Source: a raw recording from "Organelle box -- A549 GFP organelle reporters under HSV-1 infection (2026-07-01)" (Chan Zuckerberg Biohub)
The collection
Live A549 human lung adenocarcinoma cells, each well carrying one GFP-tagged organelle marker, are filmed uninfected or with mCherry-tagged herpes simplex virus 1 (HSV-1) on a spinning-disk confocal. For this marker there are 16 infected fields (well B3) and 9 uninfected control fields (well A3). Fields of one well may overlap and are not independent replicates.

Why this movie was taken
It is one infected field, MOI 3, not chosen for what it shows. Top left: GFP-tagged SLC3A2, a plasma membrane marker, as a maximum projection that may not span the cells' whole depth. Top right: label-free phase, one plane. Bottom left: the virus's mCherry, which fills infected cells, one plane. Bottom right: Hoechst (DNA), one plane. Seven frames at 0, 3, 6, 9, 12, 15 and 18 h after virus was added; 0.351 µm per pixel. Fluorescence is reduced in size, with gamma 0.7 and fixed contrast; the brightest parts can saturate. Bleaching, drift and focus are uncorrected. Cells can move, divide or detach unseen between frames.

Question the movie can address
What, if anything, happens to the membrane marker, cell shape, DNA stain and viral mCherry over 18 h after virus is added, and does it differ between cells?

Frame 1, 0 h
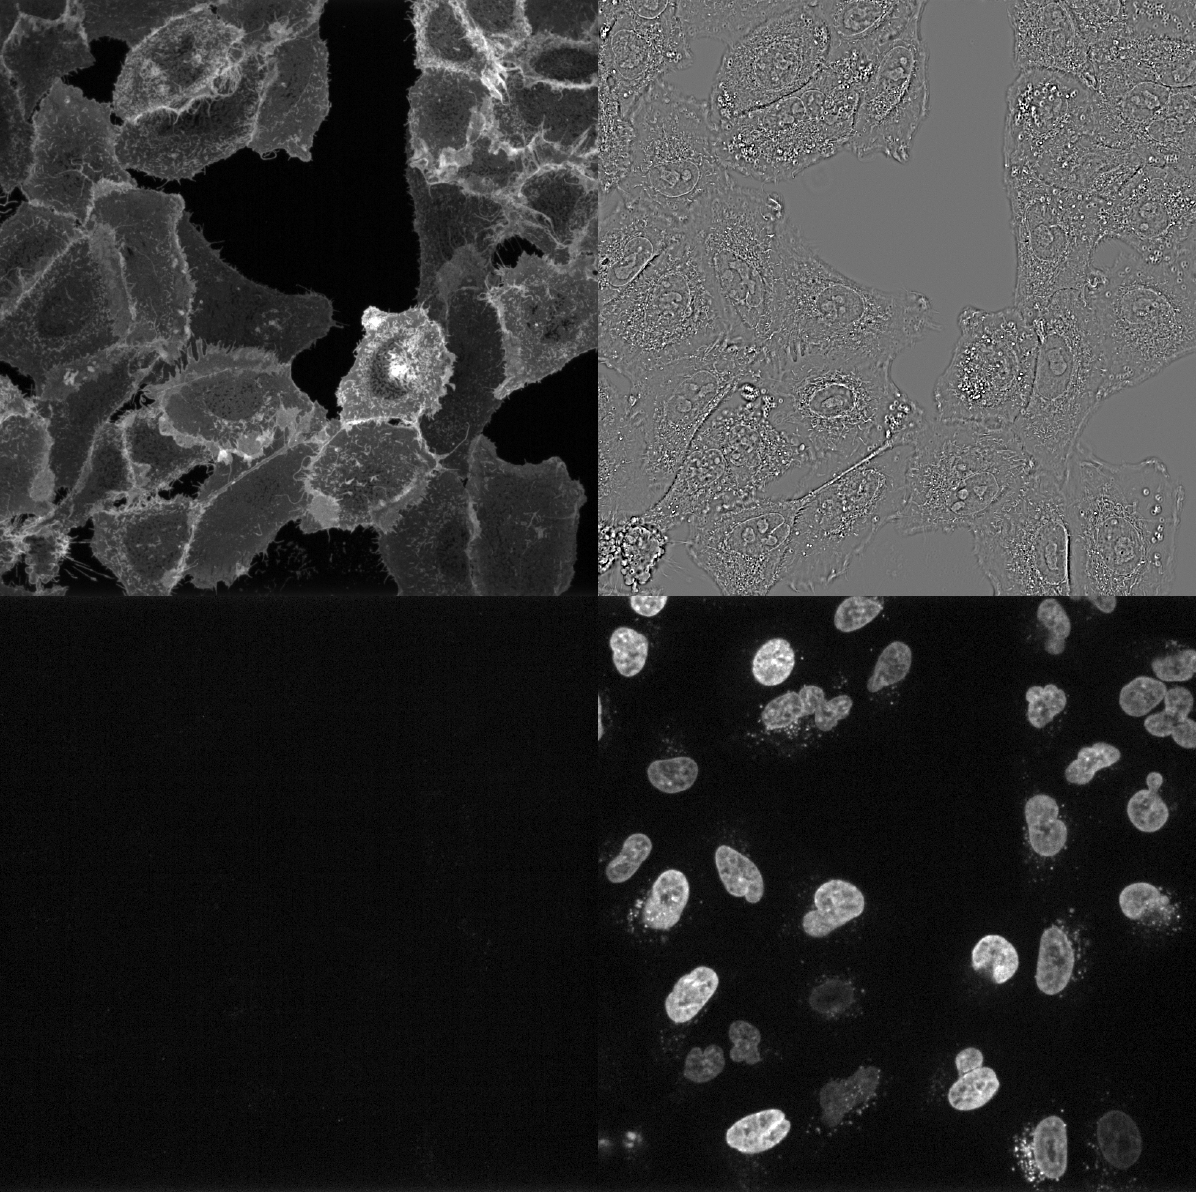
These A549 lung epithelial cells are still at their pre-expression baseline: mCherry is at background everywhere, as expected before incoming HSV-1 genomes could have driven reporter synthesis, so it cannot say which cells have taken up virus. SLC3A2 (CD98 heavy chain) normally pairs with amino acid transporter light chains, carries them to the surface and binds β1 integrins. Here it outlines flat, spread cells, concentrating at contacts, ruffles and fine protrusions along free edges. Its level varies from cell to cell, and one bright cell has a patch beside the nucleus, probably Golgi or endosomal pools. Phase shows adherent cells with clear nucleoli, apart from one granular, compact cluster that is probably dying. The nuclei are textured with Hoechst and many are lobed or indented; their brightness differs with DNA content, dye uptake or focal plane, and the dots around some probably mark dye in vesicles.

HSV-1 enters by membrane fusion, replicates in the nucleus, reorganizes chromatin and sends its glycoproteins through the secretory pathway. In other work, CD98hc gathers near the nuclear membrane during infection and aids nuclear egress. The experiment therefore asks whether the marker leaves the surface, cells retract or DNA staining changes, and whether this follows each cell's mCherry.

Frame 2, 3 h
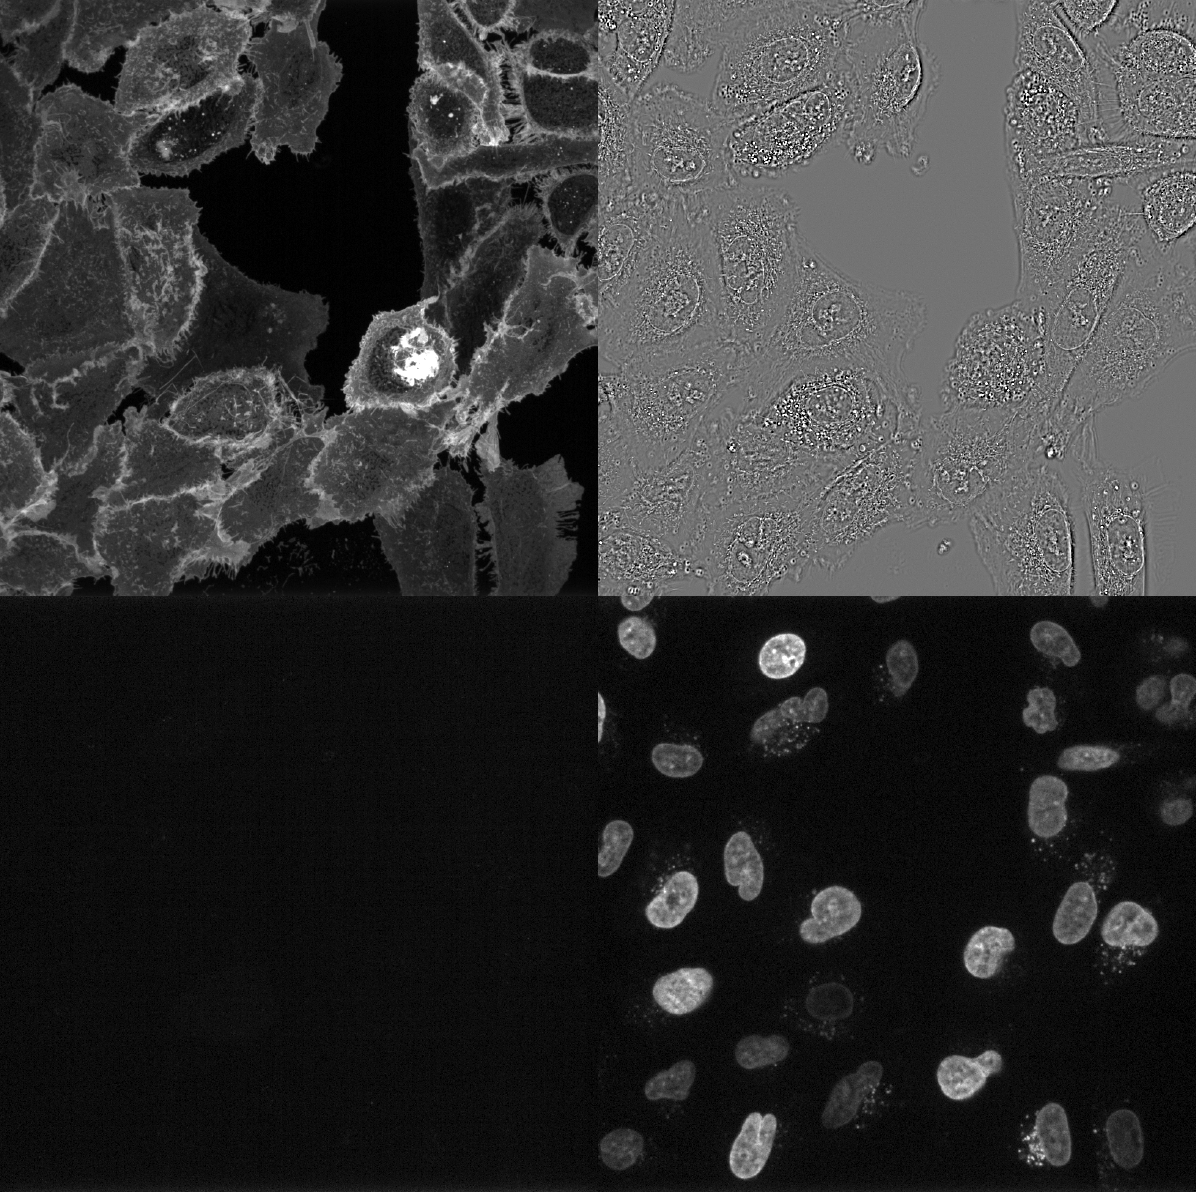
Viral reporter expression is only just starting. mCherry lies marginally above background in one spread cell with a dim nucleus and perhaps in a granular cell at the gap's upper edge; in all others it cannot yet report infection, though HSV-1 immediate-early and early genes are usually active by now. SLC3A2 still marks contacts and ruffles, and there is no general loss from the surface. The exception is the bright cell, whose internal pool has grown into a dense mass beside the nuclear indentation. That suggests build-up in Golgi or recycling compartments, through faster synthesis, slower export or more uptake; this cell has no viral reporter.

A minority of cells, including both with trace mCherry, have drawn in and become granular in phase, some with internal SLC3A2 puncta, while neighbours stay spread. Early infection, stress or ordinary motility could each explain this. Several nuclei look smoother and Hoechst has dimmed; the dim nucleus of the clearer trace expresser, already dim at 0 h, now shows a faint rim, but focus could contribute. The granular cluster is no longer evident, so its fate is unknown.

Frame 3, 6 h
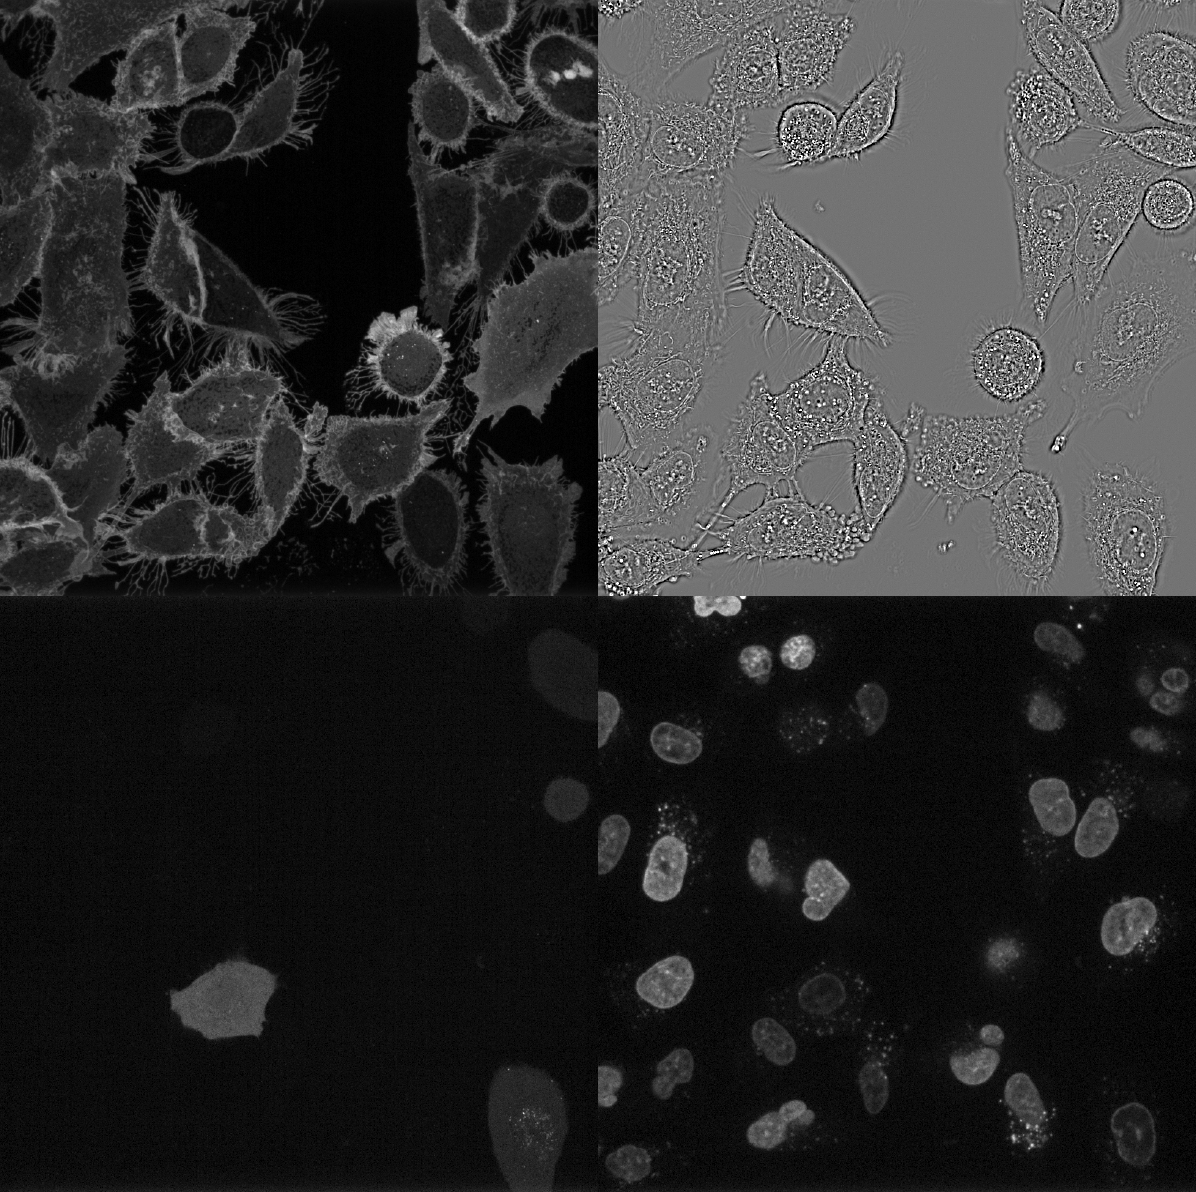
The cells have lost spread area, and viral reporter expression is now plain in a few of them. Many have drawn in or rounded, reducing cell cover from about 80% to 68% of the field and leaving SLC3A2-labelled fibres still attached to the substrate. This implies weakened adhesion or greater contractility. Uninfected fields gain cover over the same hours, so the retraction belongs to the infected well; it includes cells without detectable mCherry, so infection preceding the reporter, or a signal or inoculum effect shared by that well, remains possible.

mCherry fills one cell strongly and a few others weakly, showing unequal expression. The brightest expresser owns the dim, rimmed nucleus seen at 3 h, making early chromatin change there more plausible; another expresser also has a dim, rimmed nucleus. Both keep surface SLC3A2, although its mean signal across the cells has dropped by about a third since 3 h.

The earlier internal mass is no longer visible in its now-rounded, mCherry-negative cell, perhaps exported, degraded or outside the projection, while an mCherry-positive cell has new internal patches, so these pools do not simply follow the reporter. Above the gap, one bright nucleus is replaced by two smaller ones in adjoining mCherry-negative cells, probably a division.

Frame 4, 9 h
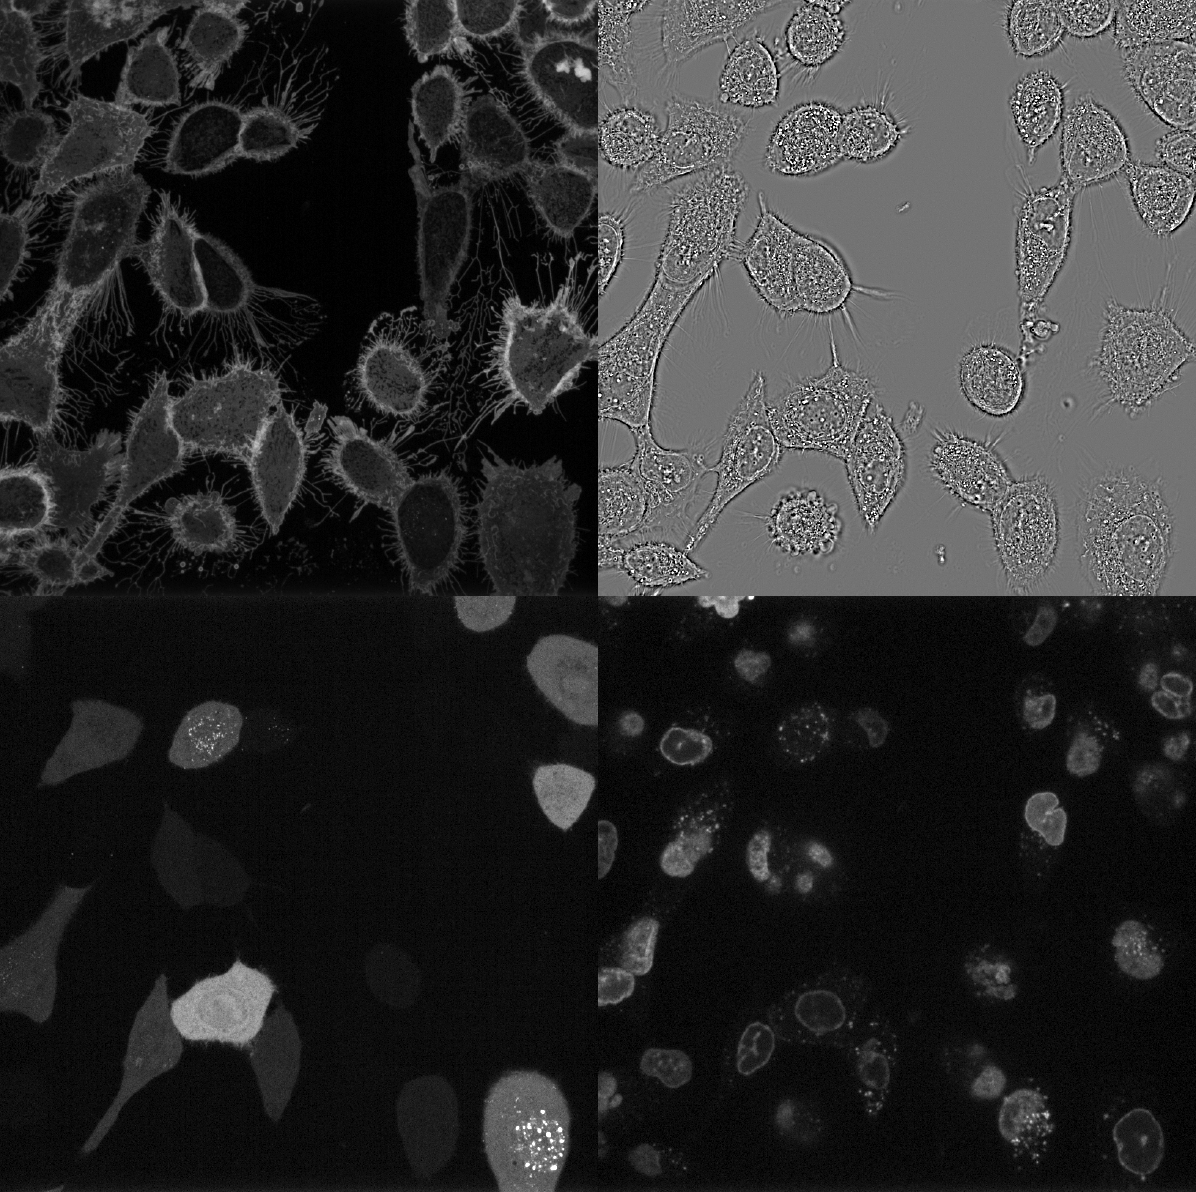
Viral expression has spread from a few cells to many, and nuclear remodelling now accompanies it. The first strong expresser is brighter, and its dim, rimmed nucleus looks rounder and larger. Two newly mCherry-positive cells, its elongated neighbour and one farther up the left side, have exchanged textured nuclei for pale interiors with Hoechst rims. This fits growing replication compartments pushing host chromatin to the nuclear edge, as followed in other cell types (PMC6832731).

Retraction continues, leaving long SLC3A2-labelled fibres, but still does not track reporter level: the brightest cell stays spread, while a blebbing cell and a newly contracted cell beside the gap remain mCherry-negative. The rounded cell that earlier held the internal mass is now weakly positive, so contraction can precede detectable reporter; its DNA, a smooth indented nucleus at 3 h, has become patchy and irregular.

SLC3A2 remains on the surface. In one expresser its patch beside the nucleus coincides with an mCherry-poor area, suggesting packed membranes that exclude cytosolic protein. mCherry puncta have brightened in one cell and appeared in another amid existing Hoechst dots, perhaps lysosomes.

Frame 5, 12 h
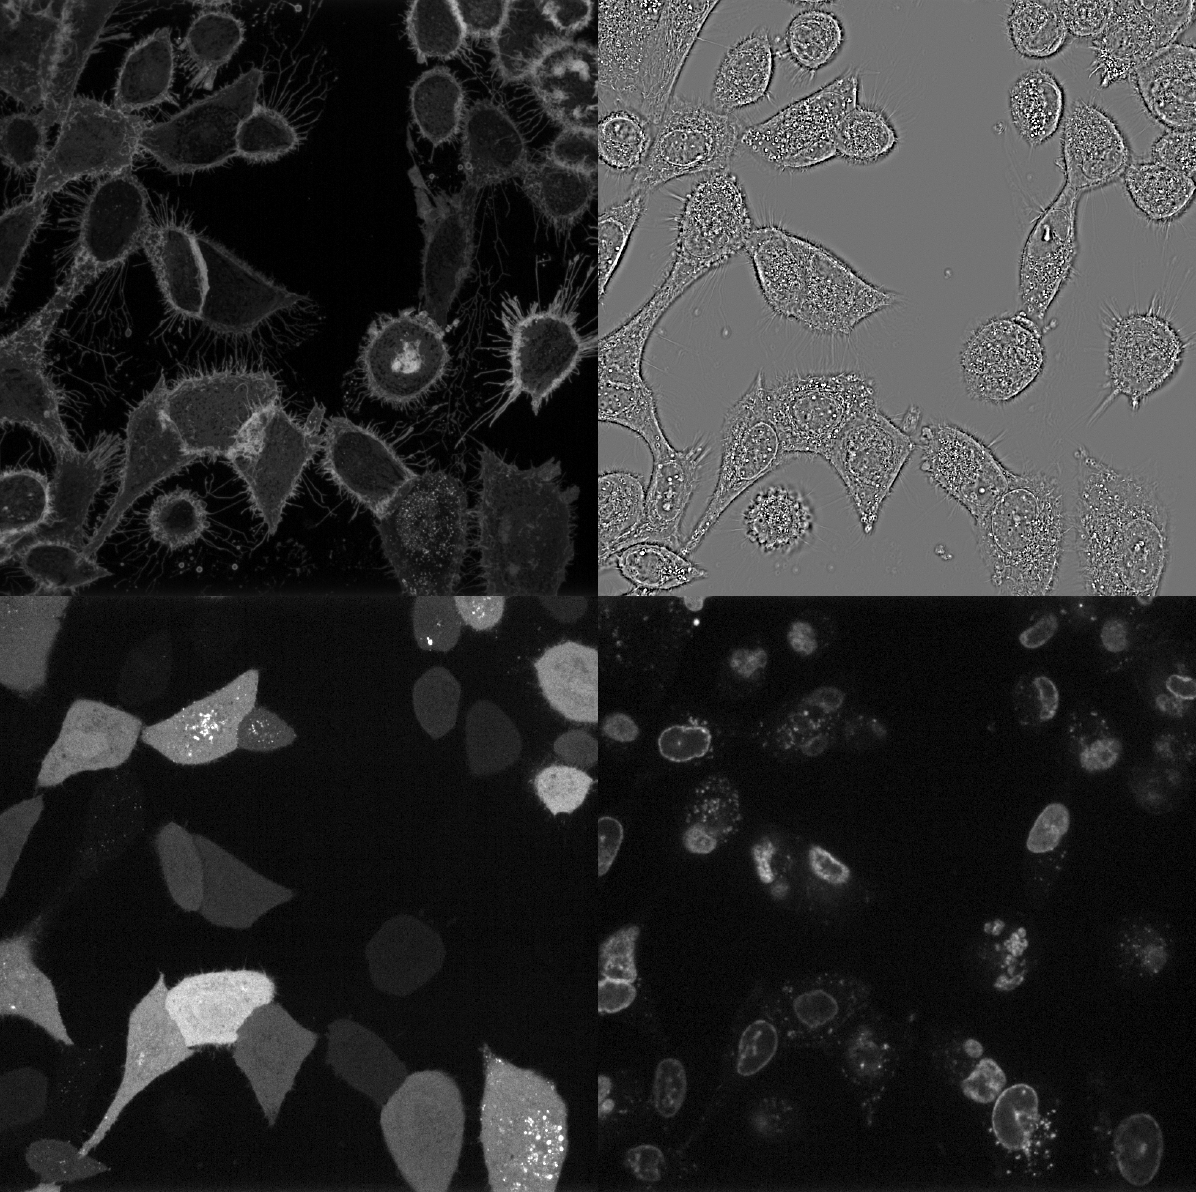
Viral expression is still spreading and strengthening, but the infected cells are not simply continuing to retract. Cell cover is levelling off at about half the field, and some cells regain area: the mCherry-rich cell with puncta has changed from oval to broadly spread, one of the central pair has extended a point, and a lower cell has flattened as its reporter rose sharply. Adhesion and protrusion therefore remain possible during infection. Conversely, the SLC3A2-bright cell beside the gap has rounded further, still without detectable mCherry.

The lower cell's nucleus now has a clear Hoechst rim, consistent with chromatin displacement, although flattening also alters the optical section. It has gained SLC3A2 puncta, probably endocytic or secretory vesicles. The upper-right expresser's internal patches have multiplied around its nuclear region, suggesting dispersed Golgi or endosomes.

The rounded, weakly positive cell again shows a large SLC3A2 mass, so its earlier absence may have been a projection effect. Its DNA, patchy at 9 h, is now clustered into bright lobes: nuclear fragmentation, extreme lobulation, or many small nuclei after a failed mitosis. The cell has widened and its mCherry is still rising, which is unlike a shrinking apoptotic cell.

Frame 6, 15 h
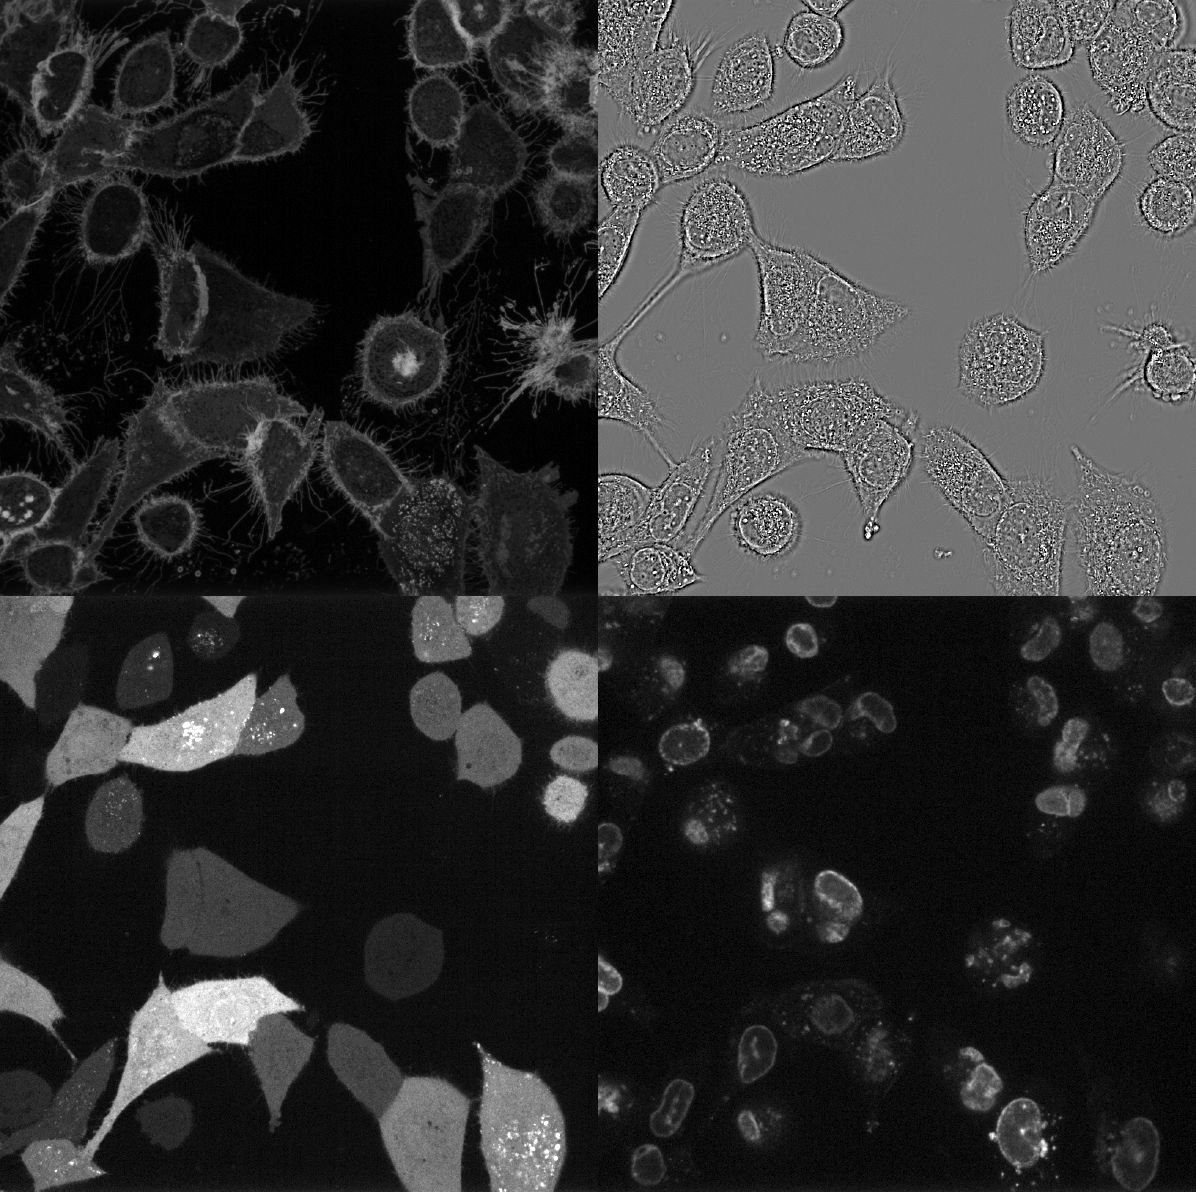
Late-appearing expression is now catching up: several cells that lacked clear mCherry at 12 h, including the oval and round cells at the upper left, now carry it, and earlier expressers brighten. The earlier blebbing cell, barely positive at 12 h, is brighter and smoother, so its blebbing was not terminal. Asynchronous infection or secondary spread could explain the lag. Retraction also still occurs: a barely positive cell at the upper left has contracted, the SLC3A2-bright cell beside the gap, still without cell-filling mCherry, has drawn back from a spray of fibres, and the elongated cell above it has shortened.

Spreading again accompanies chromatin displacement: the small neighbour of the puncta-rich expresser has flattened and shows a rimmed nucleus. The central pair has broadened, and its mCherry, about 1.5 times brighter in one partner at 12 h, is now equal across a partial dark seam. This suggests cytoplasmic exchange through partial fusion, though equal synthesis is possible and SLC3A2 still marks their contact.

SLC3A2 puncta coarsen in the lower expresser, and labelled internal structures also appear in the puncta-rich expresser and a weak expresser at the lower left, suggesting altered endosomal or secretory traffic in several cells, while surface signal persists. The rounded cell keeps its mass, and its DNA clumps are more scattered.

